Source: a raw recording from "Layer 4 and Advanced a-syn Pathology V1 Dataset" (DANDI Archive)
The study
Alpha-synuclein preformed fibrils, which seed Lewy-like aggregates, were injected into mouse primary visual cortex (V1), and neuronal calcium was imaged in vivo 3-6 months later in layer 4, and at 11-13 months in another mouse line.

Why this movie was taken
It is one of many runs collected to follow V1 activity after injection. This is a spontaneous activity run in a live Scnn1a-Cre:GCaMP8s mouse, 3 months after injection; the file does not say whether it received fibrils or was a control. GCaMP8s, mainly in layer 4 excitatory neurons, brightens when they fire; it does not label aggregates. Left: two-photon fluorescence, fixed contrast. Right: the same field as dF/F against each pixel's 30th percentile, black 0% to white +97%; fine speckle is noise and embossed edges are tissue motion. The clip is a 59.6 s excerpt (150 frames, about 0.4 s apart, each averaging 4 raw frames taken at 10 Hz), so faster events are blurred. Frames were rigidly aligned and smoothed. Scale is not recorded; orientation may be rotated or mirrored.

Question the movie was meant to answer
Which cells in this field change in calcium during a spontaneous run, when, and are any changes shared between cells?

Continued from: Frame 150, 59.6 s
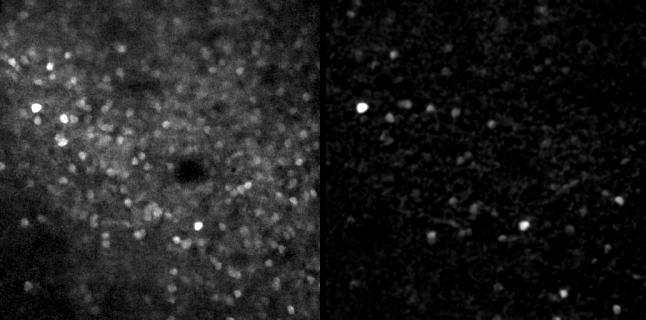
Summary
Layer 4 excitatory neurons convert spikes into somatic calcium, which GCaMP8s reports, and clearance then dims them. With no stimulus, the network stayed patchily active, driven by thalamic input, local circuits or both; the movie cannot say which. Usually about 9 of the 90 most active somata were well above baseline at once. At 0.0 s two neurons near the vessel were strongly raised; both fired again later, overlapping at 11.2-13.6 s. Activity passed among cells on staggered schedules: a cluster above the vessel at 12.8-15.2 s, edge-group neighbours at 14.8-16.0 s, and two distant cells almost together at 28.0 s. The same neurons often returned: one below the vessel burst near 6, 33, 43 and 50 s, and one below the edge group near 22, 27 and 35 s. An edge-group neuron stayed strong from 45.2 s to the end. Broad changes near 4.4, 32.8-34.0, 40.4-40.8 and 57.2 s fit movement or focus shifts; the joint somatic rise at 23.2-24.4 s may partly be one. Neuropil rose across the field near 22, 30-32 and 45-47 s, without a convincing somatic population burst.

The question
Partly answered. A scattered subset of neurons changes calcium on cell-specific schedules, many more than once. The near-vessel pair dominates at 0.0 s, but the edge-group neuron and the one below the vessel dominate at 59.6 s. Sharing among somata is weak: cells close together correlate only slightly (mean r about 0.05, with time-shifted shuffles reaching 0.03). The near-vessel pair correlates more (r about 0.74), but on few long events, and one can fire without the other, as at 18.8 s. About 20 of 90 somata were raised together at 23.2-24.4 s, barely beyond shuffled data; the same counts peaked at 27 and 30 in another run of this mouse and one of another mouse. The most widespread shared change is in neuropil, not somata. Averaging hides onset order within about 0.4 s, and a cell active most of the time would raise its own baseline and look quiet. Treatment effects cannot be judged.

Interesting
1. Some neurons hold calcium for many seconds; the edge-group neuron stays above about 65% dF/F for 14 s, although GCaMP8s has a half-decay near 0.2 s in mouse brain [PMC10060165]. This could mean sustained input, recurrent excitation or altered excitability. I am fairly sure the signals last, but unsure of the cause. Cell-attached recording during imaging would separate continued spiking from slow calcium clearance.

2. Neighbours sometimes become active in turn, as at 28.8-29.6 s and 44.8-46.8 s. This could reflect local excitation or shared thalamic input. Confidence is low because few events were seen. Faster, longer imaging with time-shuffled controls would test for repeated order; stimulating one cell would test whether it recruits the other.

3. Neuropil brightened across the field by about 12-15% near 22.0, 30.4 and 46.4 s while the tissue pattern stayed well matched, so a focus shift is a weak explanation there. In V1, neuropil activity is coherent over at least 200 µm [PMC5519560], so shared afferent or dendritic activity is plausible. Confidence is moderate that the rises are real brightness changes and low about the cause, because the vessel lumen also brightened. A calcium-insensitive marker, separately labelled thalamic axons, and running and pupil measurements would separate input, arousal, illumination and motion.

